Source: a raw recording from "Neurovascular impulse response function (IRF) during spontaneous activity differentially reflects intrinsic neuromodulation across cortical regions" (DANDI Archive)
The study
The authors image the dorsal cortex of awake, head-fixed mice through a wide-field microscope during spontaneous activity, and ask whether the coupling between neuronal activity and blood vessels depends on neuromodulation and arousal, and how it differs across cortical regions.

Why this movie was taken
It is one of many runs collected to record neuronal calcium, a neuromodulator and hemoglobin together, with pupil and whisking. Male Thy1-jRGECO1a mouse Thy1_280, no stimulus. One of two imaged hemispheres, front up, midline at left; single cells are not resolved. Panels, left to right, same field, brighter meaning more: calcium (jRGECO1a, -5.2 to +11.1% dF/F); norepinephrine (GRAB-NE, -7.6 to +3.1% dF/F); total hemoglobin change (blood volume, -2.0 to +7.0 uM); deoxyhemoglobin change (-4.7 to +7.0 uM). Processed change-from-baseline excerpt, 2 frames averaged, about 0.2 s per frame, 0 to 37.4 s, lightly smoothed; black is outside the brain mask. Vessel outlines or dimming in panels 1-2 can be artefacts. Motion and bleaching were not further corrected. Scale not recorded. Pupil diameter (fraction of eye; run median 0.41): about 0.57 at 0-3 s, 0.50 by 6-7.5 s, 0.43 by 15 s, 0.37-0.41 from 21 s. Whisking 0.07-0.22 throughout (run maximum 1.00).

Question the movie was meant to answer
How do calcium, norepinephrine, blood volume and deoxyhemoglobin vary over time and across the cortex, and how do they relate to each other and to arousal?

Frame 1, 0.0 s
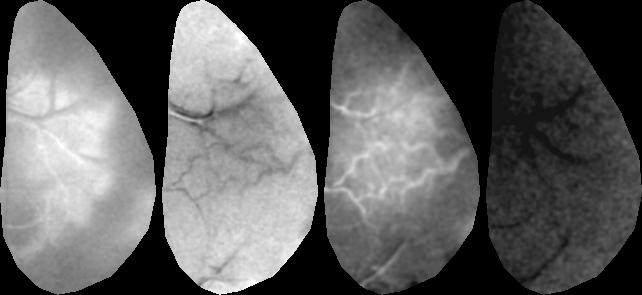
The dorsal cortex couples its activity to its blood supply. Excitatory neurons, reported by jRGECO1a, raise calcium when they fire, and active tissue normally signals arterioles to dilate, so inflow exceeds oxygen use and deoxyhemoglobin falls within a second or two. Locus coeruleus axons release norepinephrine across the cortex with arousal; in other work it alters neuronal gain, acts on astrocytes and can constrict vessels. This run tests how these signals relate as arousal drifts without a stimulus.

The mouse starts aroused, with a pupil of about 0.57 against a run median of 0.41, though whisking is weak. The norepinephrine sensor is about 1% above baseline in frontal and posterior cortex but about 1% below it centrally, where blood volume is up by about 4 uM. Hemoglobin absorption, which can rival GRAB sensor signals in size (PMC12119086), therefore probably hides a more even rise, and also draws the dark vessel lines. Calcium is more regional, strongest in a medial-to-central territory, probably sensorimotor, and weaker at the frontal, lateral and posterior edges. Blood volume is raised over much of that territory and most along winding branches, probably dilated pial arteries. Deoxyhemoglobin is low throughout and lowest in a different, converging tree near the midline, probably veins carrying well-oxygenated blood away. Together these suggest oxygen supply already exceeds demand, probably following activity before the excerpt began.

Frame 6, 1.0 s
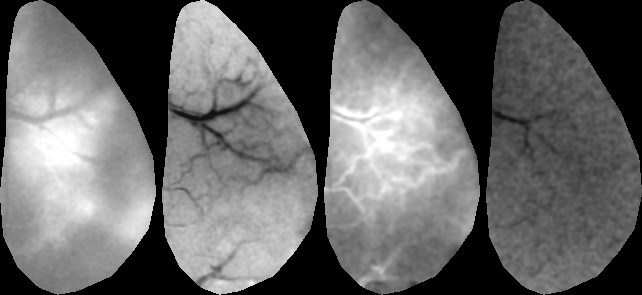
Excitatory neurons fire in a strong, widespread bout, and blood volume rises behind it. Calcium peaks near 0.4 s both in the central territory and in a separate patch at the posterior-lateral edge, probably another sensory area. By 1.0 s it has eased in that patch (about 11 to 8%) and frontally (5 to 3%), but the central territory stays near 9-11%. Distant regions are thus co-active without the whole cortex joining in equally.

Blood volume changes little until 0.8-1.0 s, then climbs broadly: by about 1.5 uM in central, frontal and posterior-lateral cortex alike. That lag fits arteriolar dilation, though activity before the excerpt may contribute, and the response reaches well beyond the most active tissue.

Deoxyhemoglobin climbs unevenly from its low level toward baseline, earliest posteriorly and last in the anterior-medial cortex and its draining veins. Earlier oversupply is probably fading, perhaps with added oxygen use by the bout.

The norepinephrine signal is highest frontally at 0.4 s, then falls across the cortex by 1.0 s, most in the center. The fall coincides with the blood increase, so absorption may explain it. Paired light and dark vessel edges suggest brain motion, making vessel-scale changes less certain.

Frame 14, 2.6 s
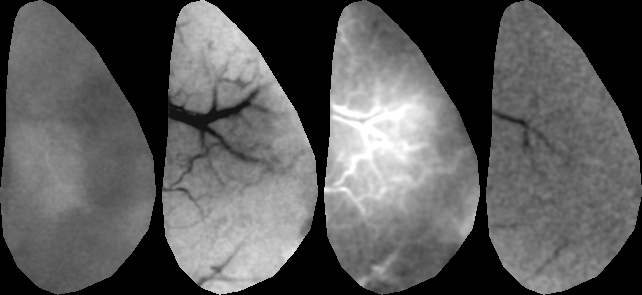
Excitatory neurons keep the central territory active until about 2.2 s, then quiet together. Calcium stays high there with a sharp lateral border, the posterior-lateral patch peaks again at 2.0 s, and both collapse by 2.4-2.6 s toward baseline, leaving a weak medial remnant. The rapid, shared fall suggests that firing dropped across linked areas; the thin bright branches in calcium follow vessels and are probably artefact.

Blood volume outlasts the calcium, staying high around the medial-central vessels at 2.6 s while the lateral branches fade, as expected if arterial dilation relaxes slowly. Deoxyhemoglobin falls again, most in anterior-medial cortex at 1.8 s, then returns near baseline, with one venous tree still low. The oversupply is therefore ending in jumps, which are fast enough that motion may contribute.

The norepinephrine signal is now below baseline over most of the cortex, by 2-3% centrally, although the pupil stays wide. It is lowest where blood volume is highest and stays at or above baseline only frontally and posteriorly, so absorption probably masks a tone that is still raised. The wide pupil shows that sustained arousal does not by itself hold calcium up.

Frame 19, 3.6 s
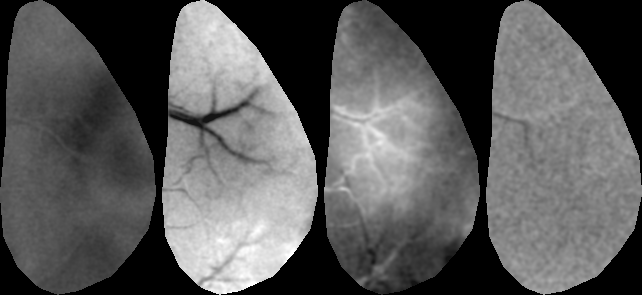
Arterial dilation is now relaxing after the active bout. Blood volume stays high until 2.8 s, then falls steadily, about a second behind the calcium collapse, as expected of slow vascular smooth muscle. The branches fade while a diffuse central rise persists; posterior cortex drops to about baseline, and one posterior-medial vessel switches from raised to reduced volume, although motion could add to that.

Excitatory neurons quiet further: the medial remnant is gone by about 3.2 s, and calcium sinks below baseline in an anterior-lateral band and posteriorly. This probably reflects reduced firing, not just indicator decay to rest.

Deoxyhemoglobin rises slightly above baseline across the cortex, and the low venous tree nearly disappears. With neurons quieter, waning inflow and washout explain this better than greater oxygen use.

Norepinephrine appears to rise, especially posteriorly, while vessel shadows thin. This mirrors the blood loss, so reduced absorption may contribute and fresh release is not established.

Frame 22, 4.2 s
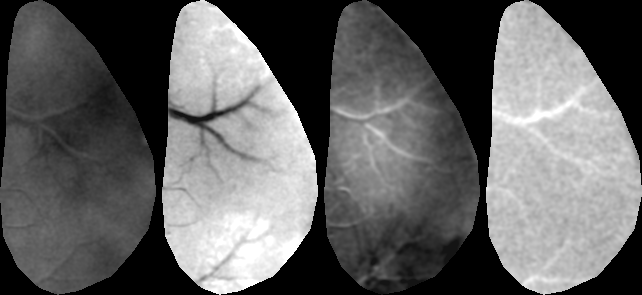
Oxygen delivery is now falling back toward, or below, demand, and the veins show it. Deoxyhemoglobin rises above baseline across the whole cortex, fastest after 3.8 s, and most in the large draining tree. Its lateral tributary rises first, while the trunk near the midline stays low until about 3.8 s and rises strongly by 4.2 s. That order fits less oxygenated blood washing medially, replacing the well-oxygenated blood left by the earlier bout.

Blood volume keeps falling centrally and drops further posteriorly, so oxyhemoglobin must be falling even more. Excitatory neurons stay quiet, with calcium low laterally, so reduced inflow explains this better than greater oxygen use. The smooth branches still high in blood volume coincide with this tree, so I was probably wrong to treat all the raised branches as arteries; these look venous.

Norepinephrine brightens most posteriorly, where blood volume is lowest, so weaker absorption remains a likely contributor.

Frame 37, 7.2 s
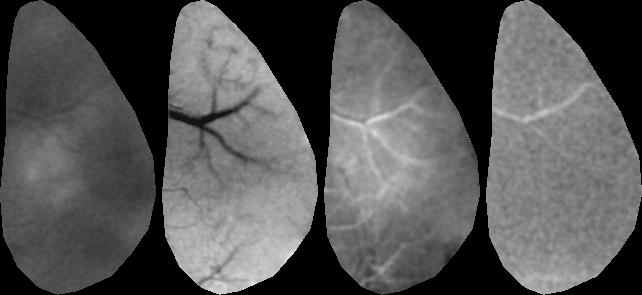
Noradrenergic tone is now easing as the pupil narrows toward 0.50. The norepinephrine signal falls across the whole cortex from about 4.4 s, from roughly 1% above baseline on average to nearly 2% below by 7.2 s, lowest centrally. Refilling blood accounts for part of this, but the signal keeps falling to 6.2 s while central blood volume stops rising, so part of the decline is probably real.

Deoxyhemoglobin peaks in the draining veins at about 4.8 s, then fades in tributaries before the main trunk and approaches baseline in tissue. Frontal and posterior blood volume recovers, so inflow is probably catching up with oxygen use; weaker norepinephrine-driven constriction is one possible cause. This recovery starts before neurons reactivate, so that activity cannot have triggered it.

Excitatory neurons are quietest in the anterior-lateral band at 4.4-5.2 s. Calcium then recovers laterally by 6.2 s, and at 6.6-6.8 s a new event appears across medial-central and posterior cortex, weaker than the first bout, before narrowing to the medial-central territory. Deoxyhemoglobin drops faster from 6.8 s and central blood volume climbs by 7.2 s, possibly the start of the vascular response.

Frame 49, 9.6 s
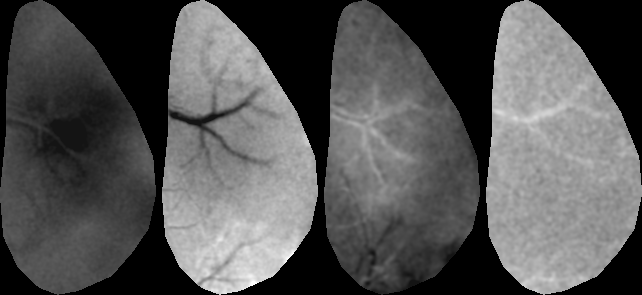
The weak medial-central calcium event now gets its vascular response: arterioles probably dilate. Blood volume there peaks at 7.6-8.0 s, roughly 0.5-1 s after the calcium, while deoxyhemoglobin dips across the cortex to slightly below baseline. Inflow therefore briefly exceeds oxygen use.

Excitatory neurons then fall silent together. Calcium drops from 8.4 s around the vein fork, spreads anterior-laterally and reaches the display floor by 9.2 s, easing laterally at 9.6 s. Blood volume falls at the same time, so absorption cannot easily explain this; probably a synchronous loss of firing does.

Oxygenation reverses too. Tissue deoxyhemoglobin climbs above baseline while the medial trunk and a posterior tributary stay low until 8.8 s. The lateral tributary turns high first, then the trunk by 9.2 s, again fitting transit through veins. Side-by-side high and low lines at 8.8 s could be unmixed streams, or motion.

Norepinephrine brightens posteriorly as blood leaves, so fresh release remains unproven.

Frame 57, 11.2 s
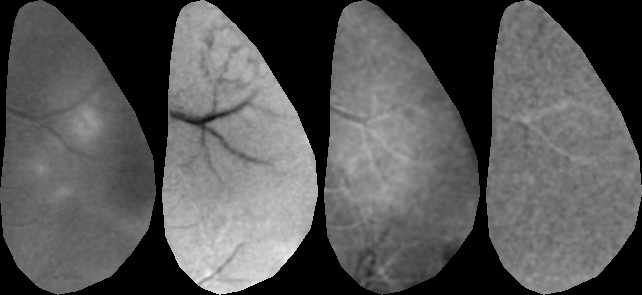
Excitatory neurons are coming out of the shared silence both broadly and region by region. Calcium stays at its floor beside the vein fork until 10.2 s, then its cortical average climbs from about 3% below baseline to baseline by 11.2 s. Frontal and lateral patches rise first, at 10.4 s, and fade by 10.6 s; at 11.0-11.2 s a compact focus appears where silence had been deepest, with smaller medial-posterior foci and a diffuse posterior rise. Rebound excitability after silence, or local input to parts of sensorimotor cortex, could produce the focus. The gap at 10.6 s argues against one continuous travelling wave.

Tissue deoxyhemoglobin stays high and the trunk peaks at 10.4 s; both then fall to near baseline by 11.2 s as central blood volume rises diffusely from 10.6-10.8 s. Inflow is overtaking oxygen use again. The relief starts before the compact focus, but the broad calcium recovery starts slightly before the blood rise, so renewed firing across the cortex may drive it; a shared cause is also possible.

Norepinephrine loses its posterior brightness as blood begins to return, favouring absorption there. Fine frontal shadows sharpen at 11.0 s, probably refilling vessels, though motion could contribute.

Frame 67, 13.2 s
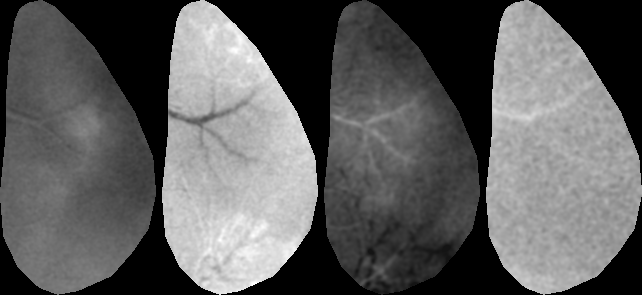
The cortex runs through another full supply-demand cycle in about two seconds. Arteries probably dilate first: blood volume peaks along winding central branches at 11.6-11.8 s, and the smooth venous fork stands out at 12.2 s as they fade. Deoxyhemoglobin falls everywhere to about 2 uM below baseline, and the trunk is lowest at 12.0-12.2 s, still low at 12.8 s when tissue has nearly recovered, as expected of outflow lagging tissue. By 13.2 s blood volume has dropped, and tissue and trunk deoxyhemoglobin are high.

The dilation follows the compact calcium focus, and the wider calcium recovery around it, by about 0.5 s. It reaches the whole cortex, but the focus gains roughly 0.7 uM more blood than its surroundings, so local firing adds to a broad response. Neurons in the focus quiet by 11.8 s, a lateral-posterior patch activates briefly at 12.2 s, and central calcium sinks at 12.6 s. At 13.2 s calcium jumps together in medial and posterior cortex while the same focus returns, so a recurrently excitable local circuit joins a wider reactivation.

Norepinephrine dims as blood fills the center, then brightens, with a posterior pattern matching emptied vessels. As the pupil is narrowing, absorption explains this better than release.

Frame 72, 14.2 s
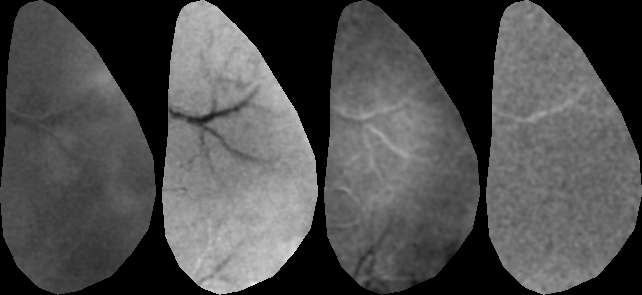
The cortex turns from oxygen deficit back to resupply, its third such recovery in about seven seconds. Blood volume climbs diffusely from 13.4 s around the vein fork and the calcium focus just lateral to it, then winding posterior-medial branches, probably arteries, fill from 13.8 s. Tissue deoxyhemoglobin falls from well above baseline to about baseline by 14.2 s. The trunk peaks at 13.4-13.6 s and stays high after tissue has begun to recover, again fitting delayed venous outflow. Deoxyhemoglobin falls even posteriorly, where blood volume is still low, so faster flow may be clearing it there.

This refilling begins within about 0.2-0.4 s of the calcium jump in medial and posterior cortex at 13.2 s, so broad firing may have helped to start it; a recurring vascular oscillation, or one input driving both, would also fit. Neurons in the focus quiet by 13.8-14.0 s as surrounding calcium sinks below baseline. A separate anterior-lateral patch activates at 14.0-14.2 s, too late to have started this dilation.

Norepinephrine dims across the cortex, most centrally, as blood returns. Absorption probably explains much of this, although the narrowing pupil also allows a real decline.

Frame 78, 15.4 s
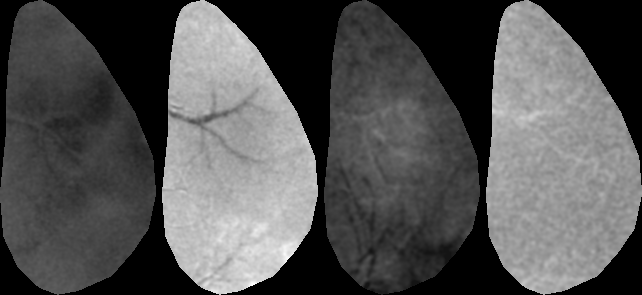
The cortex swings back into oxygen deficit as activity ebbs, with blood leaving before the deepest neuronal silence. Blood volume peaks centrally around 14.4 s and is falling by 14.6-14.8 s. Calcium eases from a small widespread rise at 14.4 s over the same interval but reaches its low only at 15.2 s. The silence itself therefore did not start the decline; the earlier ebb in firing, relaxation after the last dilation, or a vascular oscillation could have.

Tissue deoxyhemoglobin is lowest, near baseline, at 14.4-14.6 s, then climbs everywhere. The medial trunk stays low until 15.0 s as its lateral tributary turns high, and follows by 15.2 s, repeating the venous transit pattern.

Excitatory neurons shift their activity from the anterior-lateral patch to a posterior-lateral focus, strongest at 14.8 s. That focus gains only about 0.3 uM of blood relative to its surroundings. Silence then appears anterior-laterally at 15.0 s and extends toward the vein fork, perhaps as suppression following the patch's activity.

Norepinephrine brightens, most posteriorly where vessels hold least blood; with the pupil narrowing, reduced absorption remains likelier than release.

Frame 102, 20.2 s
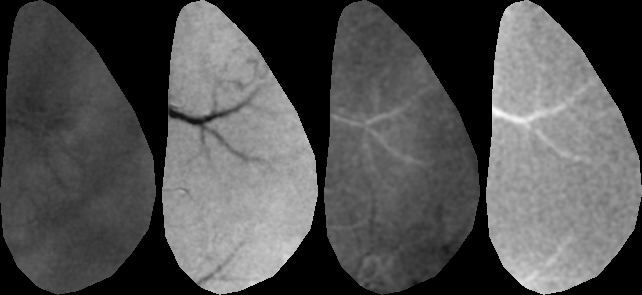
Arousal keeps waning, and the cortex now stays in mild oxygen deficit while its neurons alternate between local activity and silence. Excitatory neurons move their calcium low from the anterior-lateral patch at 16.2 s to cortex behind the vein fork by 17.0 s. Medial and posterior calcium rises together at 17.6-17.8 s. A compact anterior-lateral focus then fires from 18.2 to 19.6 s, while the cortex beside it drops to the display floor at 19.4 s, and at 19.6 s medial and posterior cortex reactivates abruptly. By 20.2 s these have faded. Such opposed neighbours suggest local excitation with surrounding suppression, or separate inputs, rather than global arousal.

The focus gains about 0.6 uM of blood over its surroundings within a second, fitting local dilation. Cortical blood volume is lowest at 19.6 s, then refills diffusely after the broad reactivation. Deoxyhemoglobin forms shallow peaks near 16.4, 17.6 and 19.6 s, and the trunk eases at 17.8-18.6 s without dropping low, so resupply is weaker than in earlier swings.

Norepinephrine dips at 17.0 s without a blood gain, so absorption cannot explain every fluctuation. It returns above baseline at 18.0 and 19.0 s before dimming as blood refills, so no lasting decline is visible here.

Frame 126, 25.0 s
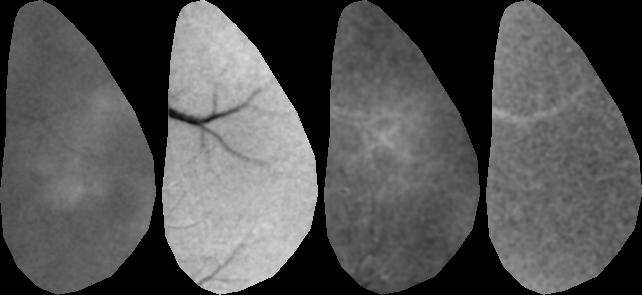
Low arousal does not abolish the supply swings: the cortex sinks into deficit twice more and is resupplied each time. Blood volume falls from 20.6 s, and excitatory neurons go silent across anterior-medial cortex at 21.0-21.8 s as a lateral patch fires at 21.2 s. Tissue deoxyhemoglobin peaks near 22.2 s, about 4 uM above baseline. With firing low, reduced inflow explains this better than greater oxygen use.

Medial and posterior neurons then reactivate at 22.0-22.4 s, blood refills most from 22.2 to 22.8 s, and deoxyhemoglobin falls. Silence returns anterior-laterally at 23.4-23.8 s and a weaker deoxyhemoglobin peak follows at 24.0 s. At 24.0 s calcium jumps again in medial and posterior cortex, becoming an oblique band and a medial-posterior focus by 24.8-25.0 s. Winding branches behind the fork, probably arteries, fill at 25.0 s and deoxyhemoglobin drops slightly below baseline. Both refillings thus follow a broad calcium rise within half a second or so, so renewed firing may help to drive them, or one input may drive both. The venous trunk recovers 0.3-0.4 s after tissue, again fitting delayed outflow.

Norepinephrine peaks as blood leaves at 21.2 s, probably through reduced absorption. It ends slightly above its 20.2 s level despite more central blood, so a small real rise is possible.

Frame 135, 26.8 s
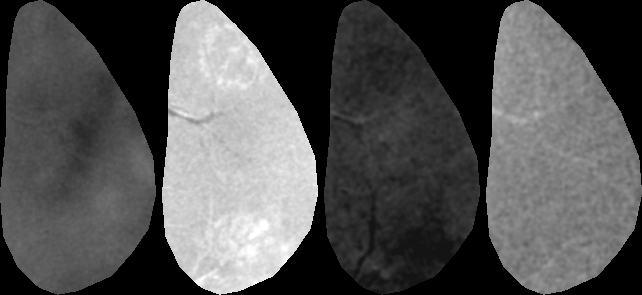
The cortex completes its resupply and swings back into deficit, with activity ebbing and blood leaving before neurons fall silent. Winding central branches, probably arteries, fill most at 25.2 s, then the smooth venous fork stands out at 25.6 s, repeating the inflow-then-outflow order. Tissue deoxyhemoglobin is lowest at 25.6-25.8 s, about 1 uM below baseline, and the trunk loses its excess. Blood volume falls everywhere from 26.0 s, to about 1 uM below baseline by 26.8 s and lowest posterior-laterally, while tissue deoxyhemoglobin rises.

Excitatory neurons in the oblique band and medial-posterior focus quiet by 25.4-25.6 s, before most of the blood loss, so the end of that activity could have let the vessels relax. Silence starts lateral to the vein fork at 26.2-26.4 s and by 26.8 s spans much of that former band, while posterior-lateral cortex stays more active. This may reflect suppression after firing, or withdrawn shared input; blood loss had already begun, so the silence did not start it.

Norepinephrine brightens most posteriorly and frontally, where blood is low; with the pupil small, reduced absorption is likelier than release. Paired edges along the trunk suggest some motion.

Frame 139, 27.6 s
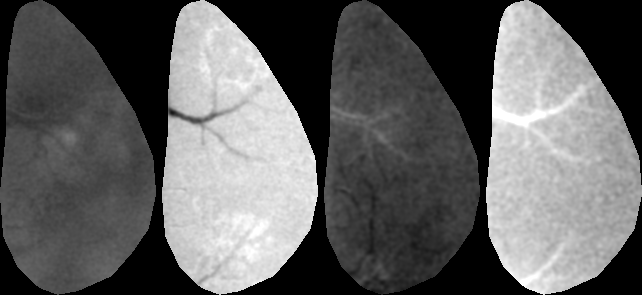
The cortex reaches the depth of this oxygen deficit, and blood starts to return before neurons recover. Tissue deoxyhemoglobin climbs well above baseline, fastest from 27.0 to 27.4 s, then levels off. The medial trunk leads its branches, and a posterior vein also turns high, so desaturated blood is draining through more than one outlet. Blood volume is lowest at 26.8-27.2 s and refills to about baseline centrally by 27.6 s, with the venous fork standing out; paired vessel edges at 27.2 s suggest some motion.

Excitatory neurons lose the oblique silent band by 27.2-27.4 s while calcium dips at the lateral edge. By 27.6 s silence sits around the medial trunk, and a compact focus fires just behind the fork, beside the former silence. This again suggests rebound or local input, and it comes too late to have started the refilling.

Norepinephrine stays raised, with a frontal ring and a posterior patch brightest at 27.0 s when blood is lowest and easing as it returns, while its vein shadows deepen as those veins desaturate. That favours hemoglobin absorption over changed release.

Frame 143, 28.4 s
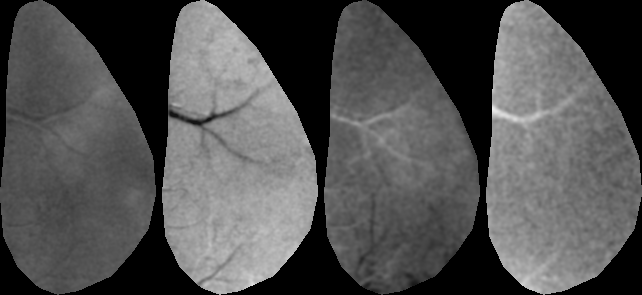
Inflow overtakes oxygen use again, and this time a broader neuronal event probably reinforces the resupply. Excitatory neurons go from the single focus behind the fork to two foci at 27.8 s, the second further lateral, then an oblique band at 28.0 s that weakens by 28.4 s as lateral cortex dims. The separate second focus suggests recruitment of linked areas rather than simple spread.

Blood volume rises fastest from 27.8 to 28.2 s, and by 28.4 s it is highest around the fork and in tissue behind it, overlapping the recent band. Local dilation may therefore add to the recovery. But refilling had begun before the band, and frontal cortex also gains blood while its calcium stays low, so a shared vascular swing remains likely.

Tissue deoxyhemoglobin falls to near baseline; the tributaries and posterior vein fade while the trunk stays high, as expected of delayed outflow.

Norepinephrine dims widely and loses its posterior patch as blood returns, again favouring absorption, though a real decline cannot be excluded.

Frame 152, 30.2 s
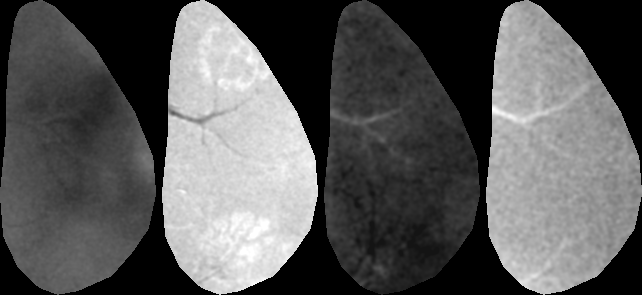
The cortex finishes its resupply and falls back into oxygen deficit, with blood leaving before neurons go silent. Blood volume drops frontally and posteriorly by 28.8 s, while the central rise persists to about 29.2 s, then falls below baseline by 30.0-30.2 s. Deoxyhemoglobin stays near baseline, with the trunk largely cleared, from 28.8 to 29.6 s; the trunk then turns high at 30.0 s as tissue climbs.

Excitatory neurons shift activity to a posterior-lateral patch, strongest near 29.2 s, which gains no clear local blood volume. Silence begins beside the fork at 29.2 s and deepens into an oblique band by 30.0 s, easing posteriorly at 30.2 s. This again fits suppression or withdrawn shared input over a vascular swing already under way.

Norepinephrine brightens everywhere as blood leaves, favouring reduced absorption. The frontal ring and posterior patch seen in the previous deficit return at 30.2 s in the same places. Fixed structures that brighten when blood is low suggest absorption over a vessel-rich or strongly sensor-expressing patch, rather than fresh local release.

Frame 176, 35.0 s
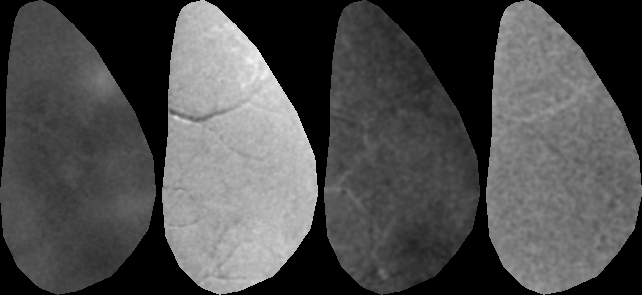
Low arousal leaves the cortex cycling between deficit and resupply, now about every 3 s, and each refilling follows a broad neuronal reactivation. Medial and posterior calcium rises at 30.2-30.6 s and again, abruptly, at 34.0-34.2 s. Blood volume refills diffusely by 31.0 s, is lowest around 32.6 s, dips again at 33.4 s, and refills by 34.2 s, when a winding posterior-medial branch, probably an artery, fills within the reactivated cortex. It is fading by 35.0 s. Tissue deoxyhemoglobin peaks near 30.6 s and 32.8 s and returns near baseline by 35.0 s; both times the venous trunk stays high after tissue begins recovering, again fitting delayed outflow.

Excitatory neurons in lateral cortex fire strongly at 31.8-32.0 s, then reach their calcium low at 32.6 s before a more posterior-lateral patch activates at 33.4-33.8 s. This suggests local excitation followed by suppression. The lateral burst gains about 0.5 uM of blood over its surroundings within a second, so local dilation continues inside the shared swing. An anterior-lateral focus appears at 34.6-35.0 s.

Norepinephrine's frontal ring vanishes on refilling and returns at 32.0 s as blood leaves, again behaving as a blood-linked artefact.

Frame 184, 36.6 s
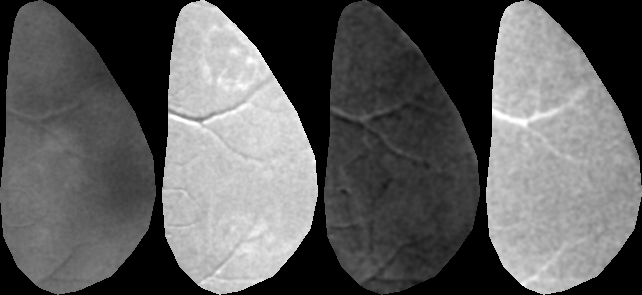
The cortex drops into another deficit, and this time neuronal silence precedes the steep loss of blood. Excitatory neurons lose the anterior-lateral focus by 35.2 s as silence starts beside the vein fork. It spreads anterior-laterally by 36.0 s, while a lateral focus fires briefly at 35.6 s. Frontal-medial and lateral patches activate on either side of the silent band at 36.2 s, the lateral one strongly, and fade as the band shrinks at 36.4 s. By 36.6 s the band is gone and calcium jumps by almost 3% across medial and posterior cortex, with a brighter spot behind the fork, so the silence ends in a broad reactivation as well as local firing.

Blood volume declines gently until 36.0 s, then falls sharply as tissue deoxyhemoglobin climbs. Reduced firing may therefore deepen this withdrawal, although the vascular swing was already turning. Deoxyhemoglobin in the trunk and in tissue turns upward almost together, from about 35.0-35.2 s, so venous delay is not evident on this rise.

Norepinephrine brightens overall and its frontal ring returns, but it dips at 36.4 s despite blood loss, so absorption cannot explain every change.

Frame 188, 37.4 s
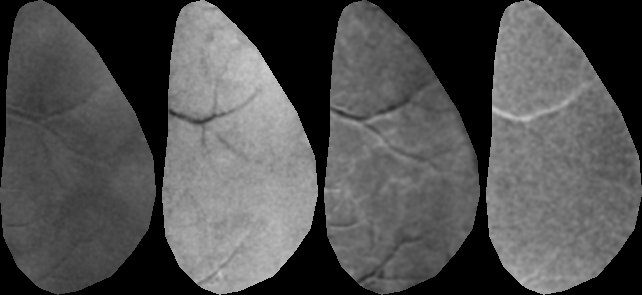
The cortex is resupplied once more after the broad reactivation, while its neurons quiet again. Blood volume climbs diffusely from 36.8 s, just after medial and posterior calcium peaked at 36.6 s, going from slightly below baseline to 1 uM above it, and fine winding branches behind the vein fork, probably arteries, fill by 37.2-37.4 s. Tissue deoxyhemoglobin falls to near baseline after 36.8 s. The tributary and posterior vein fade, but the trunk stays high, again fitting delayed outflow; paired vessel edges at 37.4 s suggest motion.

Excitatory neurons lose the medial-posterior activity, including the focus behind the fork, by 37.0-37.2 s, and calcium stays low laterally. Firing has thus ended before the vessels are fullest, as expected of a vascular response that lags it, although an input shared by neurons and vessels would look similar.

Norepinephrine dims by about 2%, to below baseline, and its frontal ring vanishes by 37.0-37.2 s as blood returns, favouring absorption. Across the excerpt the sensor's raw signal does not fall with the pupil; it averages lowest early, when blood is highest. Allowing for absorption, tone was probably raised by 1-2% at the start and settled by about 7 s. The swings persist, so high arousal is not required for them.

